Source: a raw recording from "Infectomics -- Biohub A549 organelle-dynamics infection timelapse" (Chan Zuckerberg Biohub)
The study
Live A549 human lung adenocarcinoma cells carrying fluorescent reporters are filmed in 3D on Mantis, a combined label-free and light-sheet microscope, in three conditions: uninfected, dengue virus (MOI 5) and Zika virus (MOI 5).

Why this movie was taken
It is one of 81 fields of the dengue well, in a collection made to record organelle and cell dynamics during infection; it was not chosen for what it shows. Left panel: fluorescence, green = CAAX-mScarlet (plasma membrane), magenta = H2B-IFP (nucleus). Right panel: label-free phase of the same field, one plane. 11 frames, 120 min apart, from 5 h to 25 h after infection (taking the archive's 'hours post perturbation' as the first frame); 0.260 µm per pixel. No channel reports which cells are infected. Fluorescence is a projection that may not span the whole cell depth, reduced in size, at gamma 0.7 and fixed contrast; the brightest parts can saturate. Bleaching, drift and focus are uncorrected. Fields of one well can overlap, so they are not independent replicates. Uninfected (B2) and Zika (B4) fields are separate movies.

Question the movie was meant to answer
What, if anything, changes in the shape, membrane, nuclei and number of cells in a dengue-exposed well over these hours?

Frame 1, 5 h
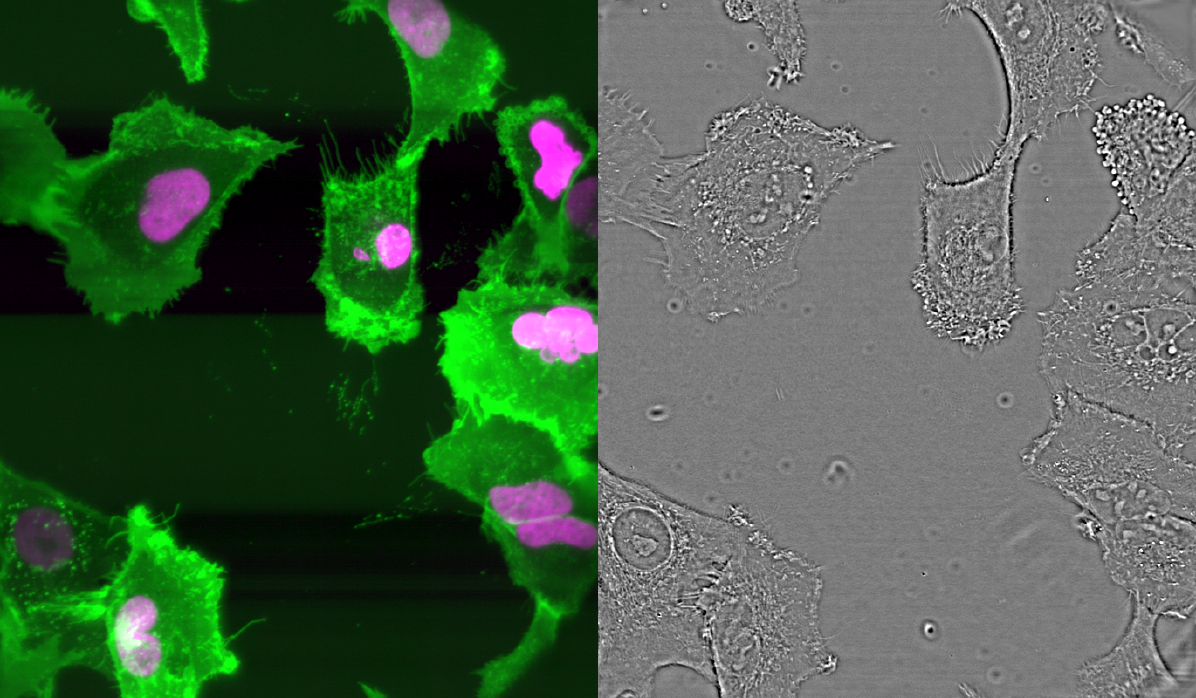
These are A549 cells, a migratory epithelial-type carcinoma line, attached to the substrate as loose clusters and single cells with open ground between them. CAAX-mScarlet, held in the inner leaflet by its lipid tail, outlines the plasma membrane and some internal membranes, while H2B-IFP marks chromatin. In other work, dengue enters by endocytosis, translates and replicates on remodelled ER, and releases most new virus only after many hours. The experiment therefore asks whether shape, membrane, nuclei or cell number change as that cycle runs, although no reporter identifies infected cells.

At 5 h most cells are well spread and look motile. The central cell has long, thin fibres along one concave edge and dense ruffles at the opposite end, which suggests retraction behind and protrusion ahead. It remains joined to its upper neighbour by a narrow bridge, and membrane fragments on bare substrate are probably tracks left by cells that passed. One cell in the right-hand cluster already carries round, bleb-like protrusions around its margin, so it may be stressed or rounding.

Several nuclei are abnormal: the central cell has a small extra chromatin body, probably a micronucleus, and a neighbour has a multilobed nucleus. Such defects are common in aneuploid cancer lines and probably predate infection, making them a baseline rather than a viral effect.

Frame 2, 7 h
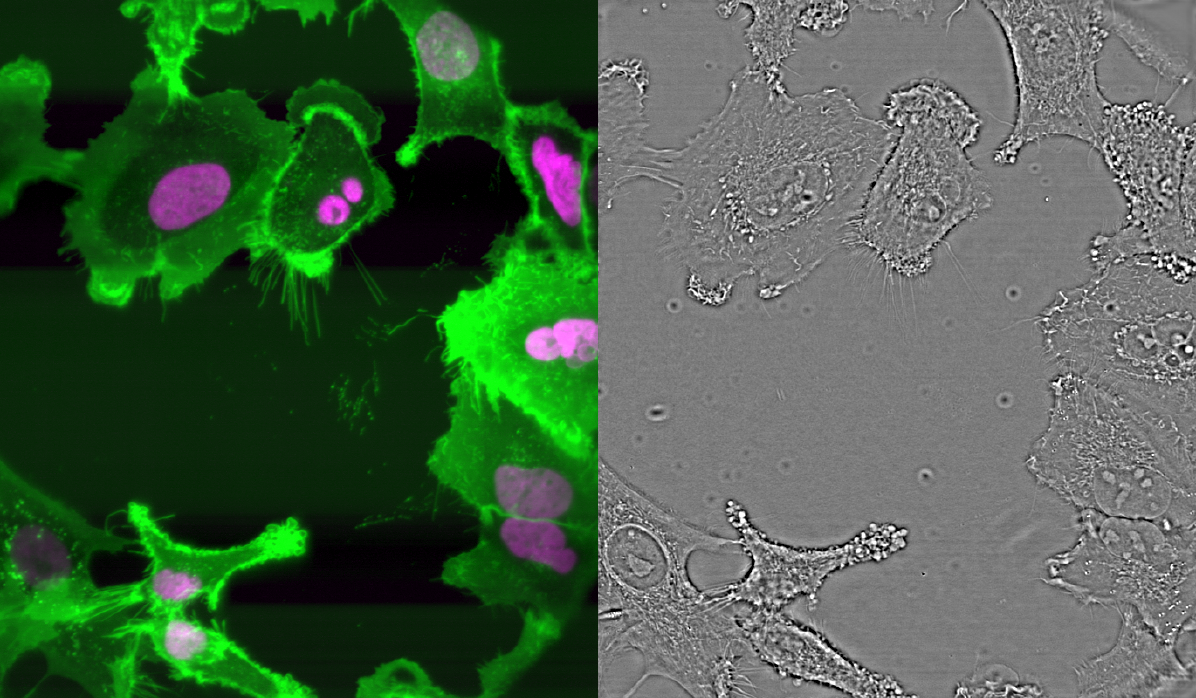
The central cell has repolarised and migrated. It broke the bridge to its upper neighbour, moved up against the large cell to its left, and now extends a broad curved lamella at its upper end. Long retraction fibres trail from its lower margin, so the ruffled end I read as its front did not persist as one. Its chromatin now forms two rounded bodies, the larger ring-like; the second may be the earlier micronucleus reshaped or a lobe seen from another angle.

At lower left, the cell with a two-part nucleus has given way to two bodies, each with one smaller nucleus and knobbly protrusions. Division followed by respreading is the likeliest reading, although a binucleate cell splitting or overlapping neighbours separating would look similar.

The blebbed cell on the right remains attached and has elongated, which weakens the idea that it was rounding up to die. The membrane tracks have stayed put, supporting deposition on the substrate. Migration of this kind is ordinary A549 behaviour and does not reveal infection.

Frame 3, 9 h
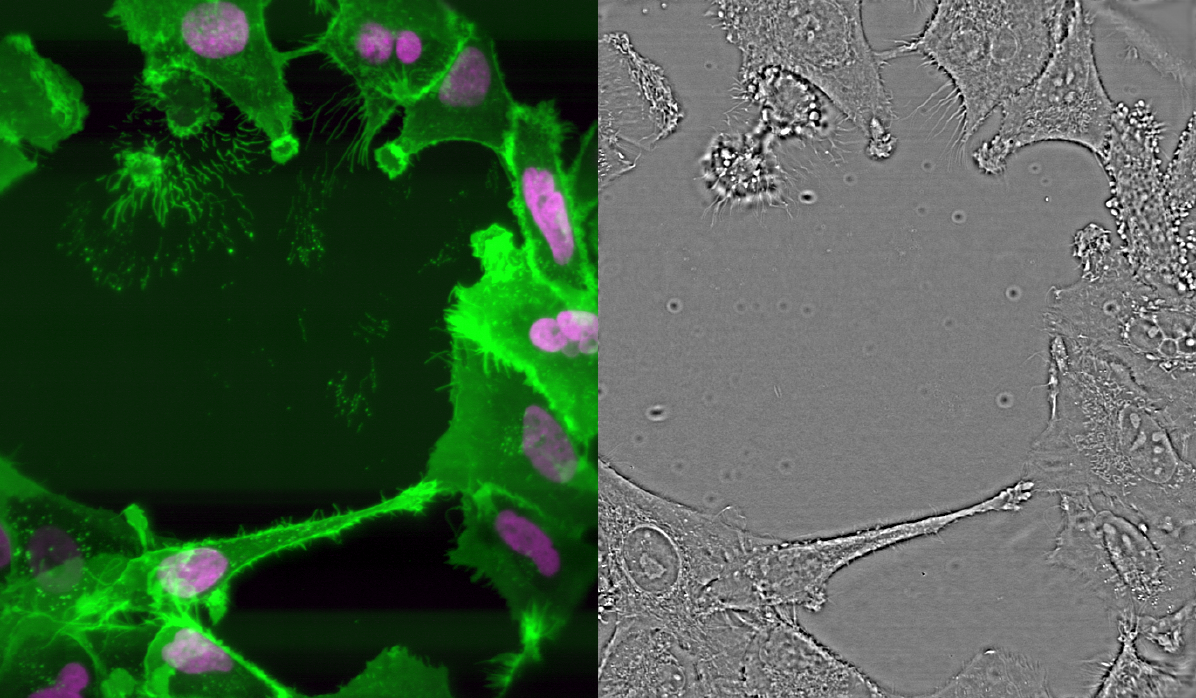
The large cell at upper left has probably rounded up and is dividing. Two compact, blebby bodies now sit side by side within its former footprint, and a fan of retraction fibres and membrane dots reaches out to about where its lower edge was. In other adherent cells such fibres keep a mitotic cell anchored and guide respreading. No clear H2B signal shows in either body, perhaps because the chromatin lies above the projected depth, so death with fragmentation remains possible; the next frame should separate the two.

The neighbouring cell with paired chromatin bodies has apparently crawled up to the upper-right cell, leaving long fibres and a dotted trail. The pair persists, favouring a stable nuclear abnormality.

At lower left, the knobbly cells have smoothed and spread, supporting post-mitotic recovery, and one has extended a long process to the right-hand cluster. There, two adjoining cells have moved apart. None of this identifies infection.

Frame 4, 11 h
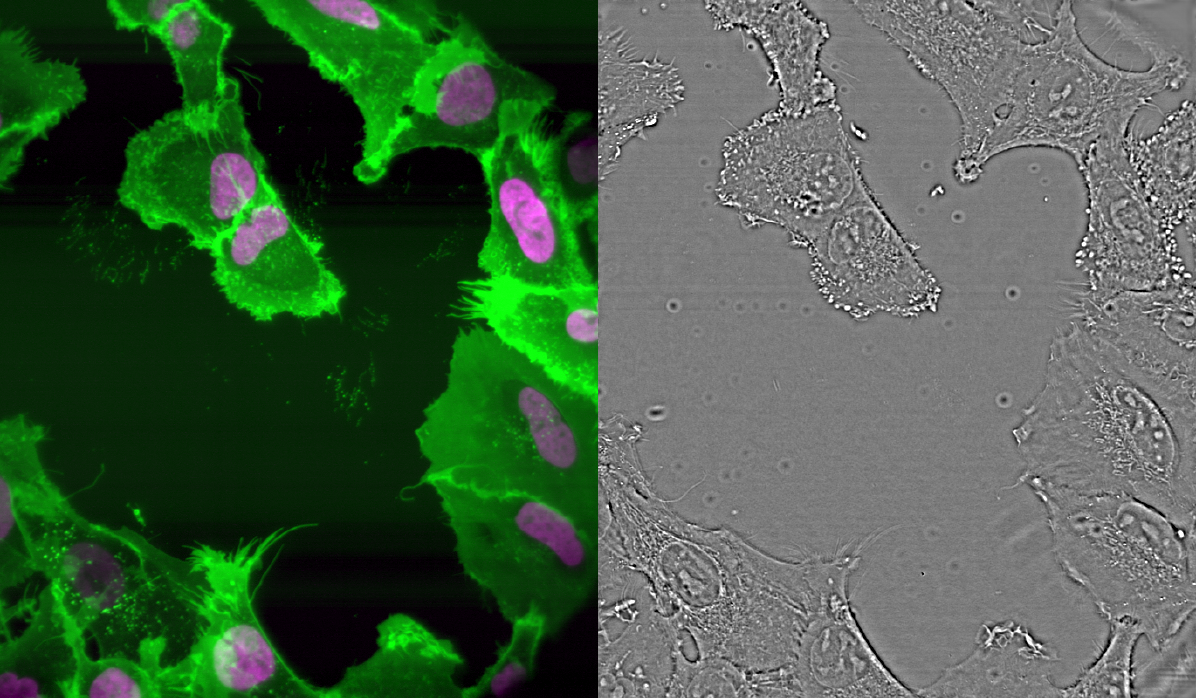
The rounded pair has resolved as a division, so the death reading can be dropped. Where two compact bodies sat at 9 h, two flattened cells of similar size now lie side by side, each with an interphase-like, H2B-positive nucleus, one of them kidney-shaped. CAAX marks a bright border between them, probably the new daughter-daughter contact. Their frilled outer margins suggest that Rac- and actin-driven protrusion is respreading them into open ground, while part of the mother's membrane-dot track remains behind on the substrate.

At lower left, the long process toward the right-hand cluster has withdrawn. A fan of spikes now points that way from a nearby cell, probably retraction fibres of the same cell. In the right-hand cluster, two cells have broadened and meet again along a shared edge, so their earlier separation was temporary.

This dividing cell completed mitosis and respread in the dengue-exposed well, but its infection status is unknown.

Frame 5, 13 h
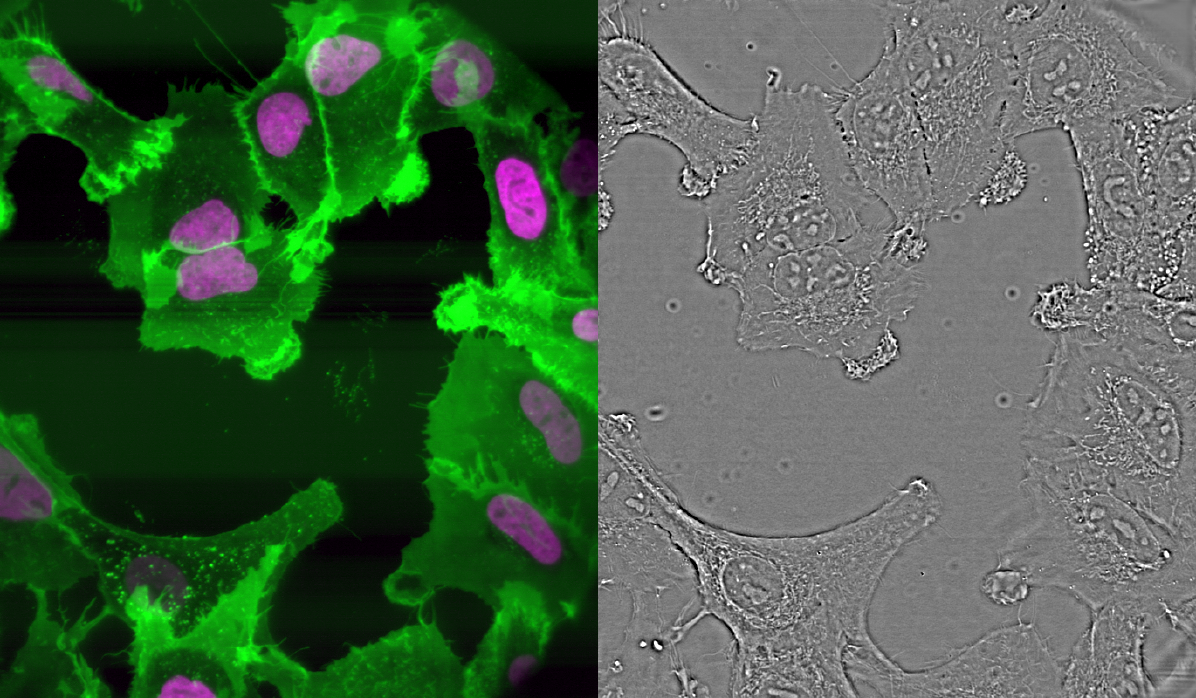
The two daughters have finished respreading and are joining an epithelial-like sheet. Both are now broad and thin, so their flattened nuclei show several nucleoli in phase. The nuclei press close on either side of a thin CAAX-marked line, so the daughter-daughter contact has persisted, with small overlapping flaps at its ends. The lower daughter carries a dense ruffle at its free edge, probably actin-driven membrane folding back where it advances over open ground.

Cells above have moved down to meet the pair, leaving a small gap and a tangle of membrane where the margins touch. Two of them share a long, straight border. One more nucleus is visible there than before, most simply explained by a cell migrating in from outside the field; I cannot exclude an unseen division.

At lower left, the cell with weak H2B and many CAAX-positive puncta, probably endosomal or Golgi vesicles, has pushed out a broad arm. The puncta surrounded its nucleus from the first frame at 5 h, so they are a standing feature of this cell and do not diagnose infection. No cell shows clear death, and spreading, contact and migration continue.

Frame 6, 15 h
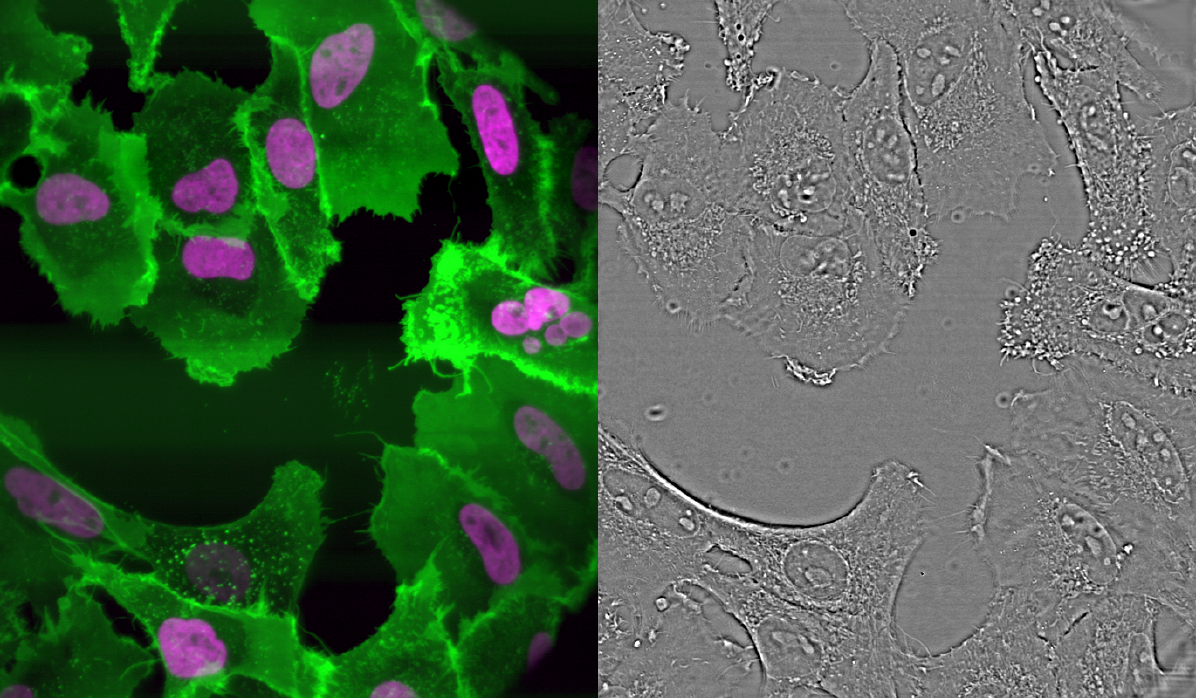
The right-edge cell has crawled into the open ground, bringing into view a nucleus divided into several rounded, H2B-positive lobes or separate micronuclei. The defect is old: a bright cluster of lobes stood at the same edge from 5 to 9 h, and only one remained in view at 11 and 13 h because the rest lay beyond the field. A mitotic error or failed cytokinesis before filming is likelier than apoptosis, since the cell stays spread, with phase-visible nuclear outlines and a broad, CAAX-rich, ruffled front with long fibres. Dengue cannot be assigned as the cause.

The sister cells remain joined while their nuclei have moved slightly apart, to about 18 µm between centres. Their border has widened into a strip over the lower nucleus, probably overlapping lamellae. The lower sister still advances behind its ruffle, and a cell from upper left has migrated down to seal against both.

To their upper right, one neighbour has narrowed into a wedge while the next has replaced its compact ruffle with a thin, broad lamella. A gap has opened between that cell and the right-hand cells, so contacts are being remade rather than simply accumulating.

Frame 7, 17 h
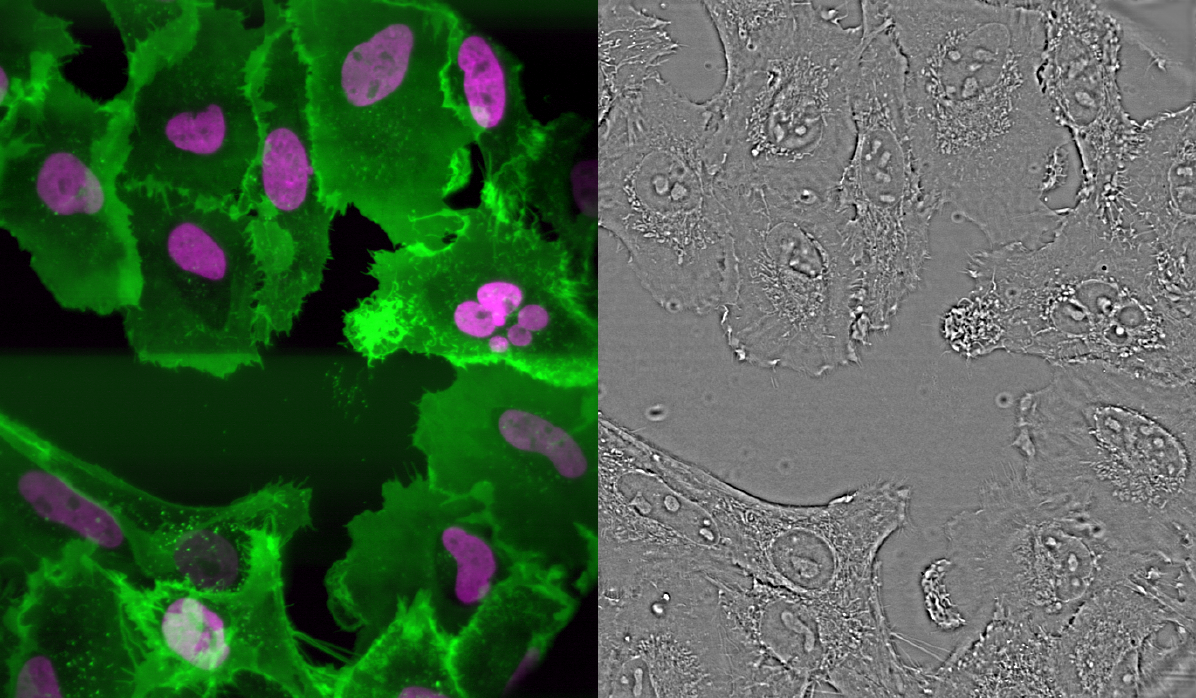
The sheet is closing its gaps again. The broad cell at top has driven its lamella down and to the right, meeting the multi-lobed cell and the elongated right-hand cell; only a small hole remains, bordered by a ruffle and membrane folds where the cells meet. The wedge-shaped neighbour has respread with a frilled free margin, so its narrowing at 15 h was temporary.

The multi-lobed cell has kept advancing, its front ruffles now gathered into a dense CAAX-rich tuft. Its H2B bodies remain smooth and separate, without obvious further fragmentation, which strengthens micronucleation over apoptosis.

The sister nuclei have moved further apart, and the overlap strip has become a jagged, interlocking border. The lower sister has lost its compact ruffle for a flatter edge.

At lower right, a cell has advanced into the gap with a curved ruffle, its nucleus now kidney-shaped, probably deformed during migration. No clear death or infection-specific change is visible.

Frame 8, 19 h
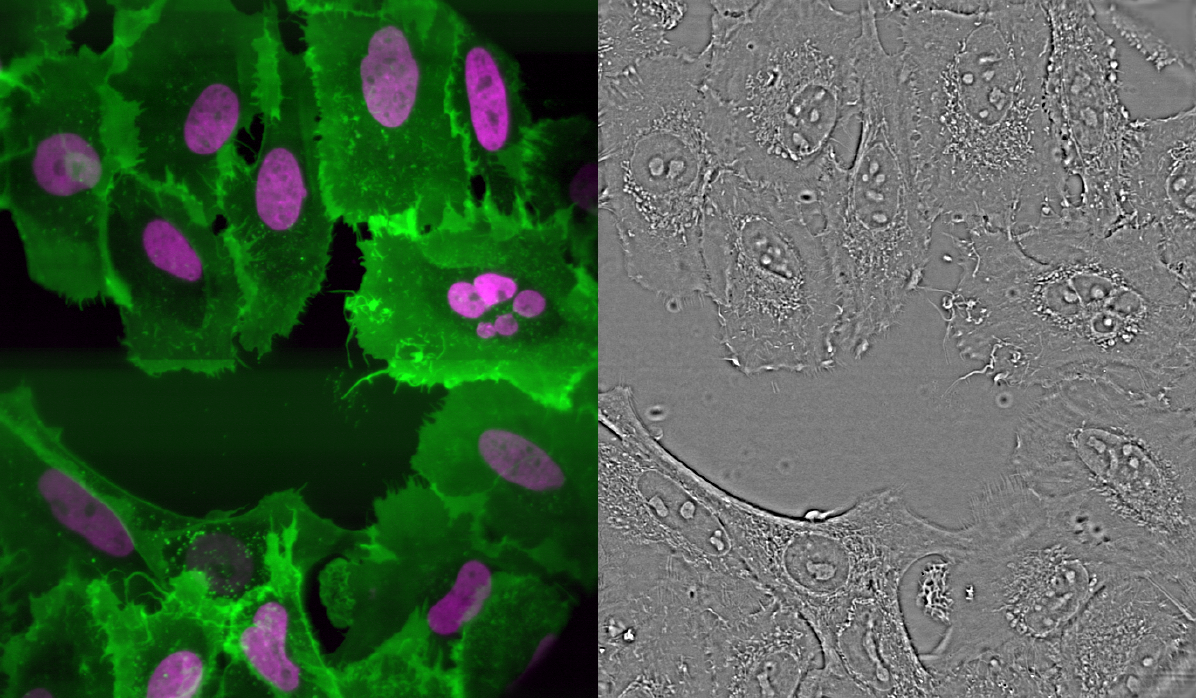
The cells bordering the open ground are still joining up by spreading. The puncta-rich cell with weak H2B has pushed its arm across to the lower-right cell, and their meeting edges now enclose a rounded hole. The lower-right cell's ruffle persists inside it, and its kidney-shaped nucleus has straightened, as expected of reversible deformation during movement.

The multi-lobed cell has lost its dense tuft. A broader front now carries scattered membrane folds and a few long, curved processes, probably because the ruffle dispersed as the lamella flattened. Its H2B bodies remain smooth and separate, against progressive apoptotic fragmentation. The small hole above it has largely closed along a CAAX-rich border.

The sister nuclei have separated further, while narrow gaps have opened beside the wedge-shaped neighbour, so contacts remain changeable.

At the bottom, two interphase-like nuclei occupy the area where one stood out at 17 h; migration from below the field seems likelier than division. Death and infection-specific changes remain unseen.

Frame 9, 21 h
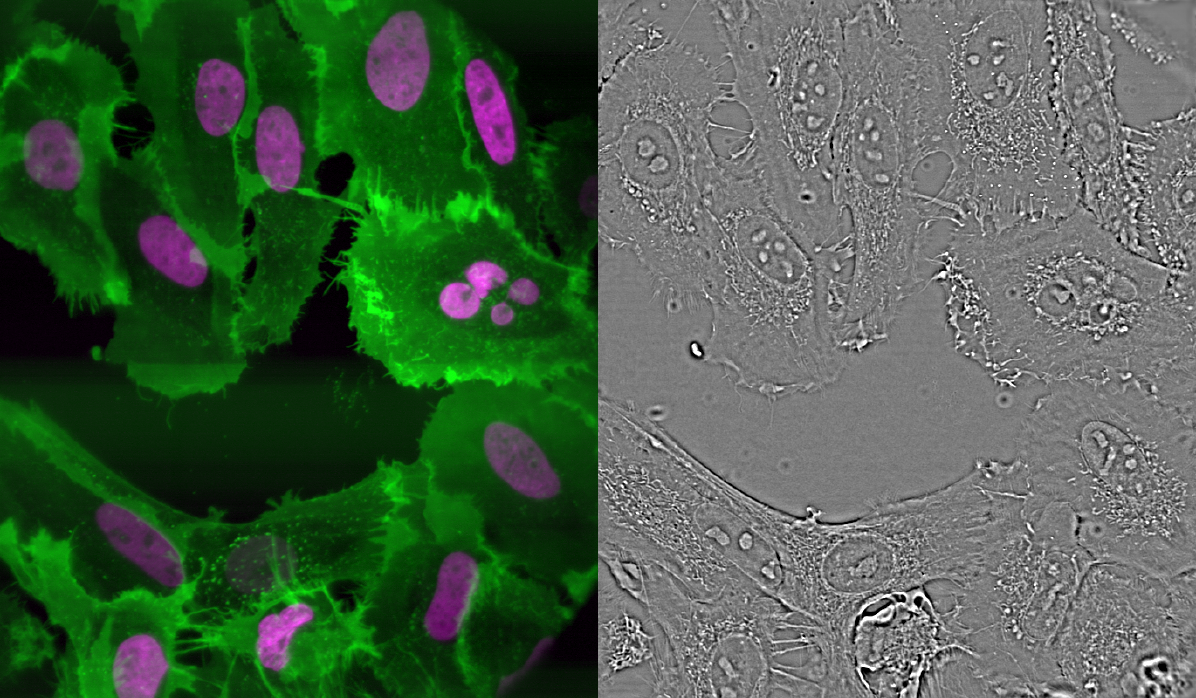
A cell at the bottom has rounded up and is drawing in its margins. At 19 h it was spread, with a smooth, elongated nucleus; now phase shows a compact, strongly refractile body, and its H2B-positive chromatin is shorter, folded and brighter in places. CAAX-positive fibres radiate from it, some lying across the neighbouring weak-H2B nucleus, probably retraction fibres still anchoring it. Entry into mitosis fits, as with the earlier division, but no metaphase plate is visible and the contour is irregular, so early death remains possible.

The puncta-rich cell has moved right and closed the rounded hole, where the lower-right cell's ruffle has gone. Fine parallel lines in its arm suggest actin bundles under tension.

The lower sister has advanced into open ground; the straight step in brightness across its front is an imaging seam. Behind it, fibre-spanned gaps have opened between neighbours. The multi-lobed cell stays spread, its H2B bodies smooth, though fewer are distinguishable, perhaps because they overlap.

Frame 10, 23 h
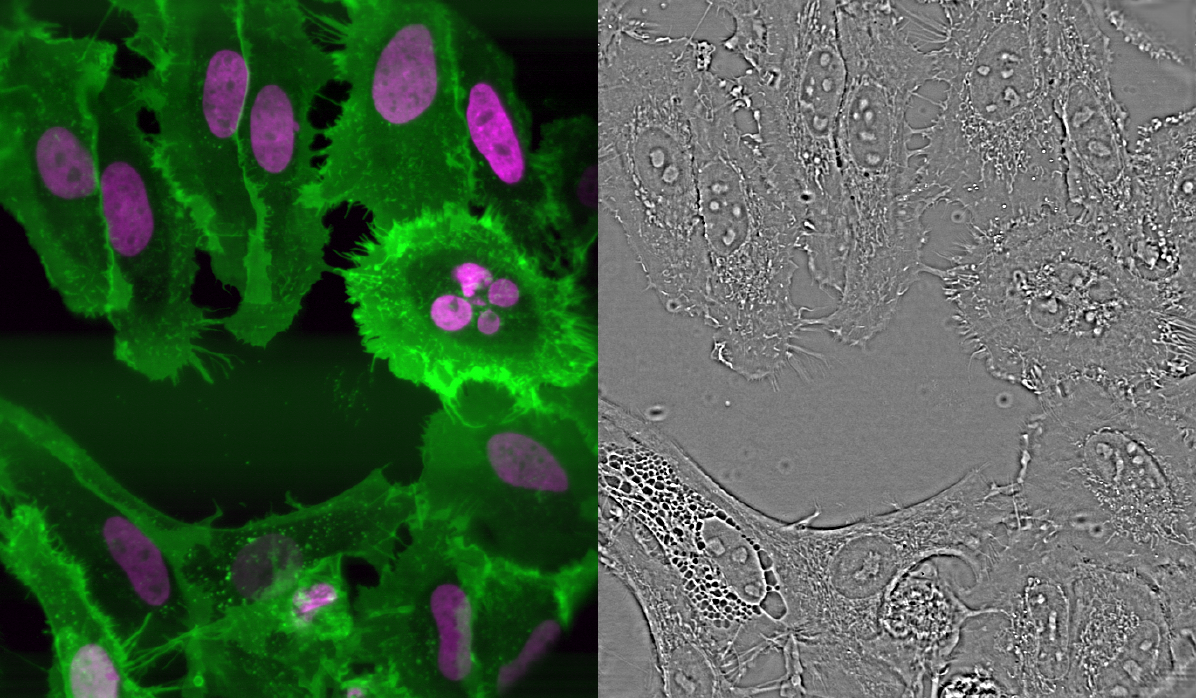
The spread cell at lower left has become massively vacuolated. At 21 h its cytoplasm was granular; now phase shows a foam of closely packed vacuoles pressing around its nucleus, while the H2B signal stays smooth and unfragmented. CAAX does not clearly outline them, so swollen ER or late endosomes seem likelier than freshly internalised plasma membrane. In other work, Zika virus can drive ER-derived, paraptosis-like vacuolation (PMC6971992). This is the first plausible cytopathic change here, and three uninfected fields show no such foam at this hour, but one cell without an infection marker cannot establish dengue as its cause.

The cell below stays rounded after two hours, with fibres still tying it to its neighbours. Its chromatin has compacted into a small, possibly two-banded mass, so delayed mitosis and early death both remain open. Another refractile body has appeared at the bottom edge beside a speck of condensed H2B, perhaps a dying cell.

The multi-lobed cell has drawn into a rounder outline fringed with spikes, probably partial retraction; its chromatin bodies persist. The lower sister's nucleus has moved back from its front, now fibre-fringed, suggesting its advance has stalled.

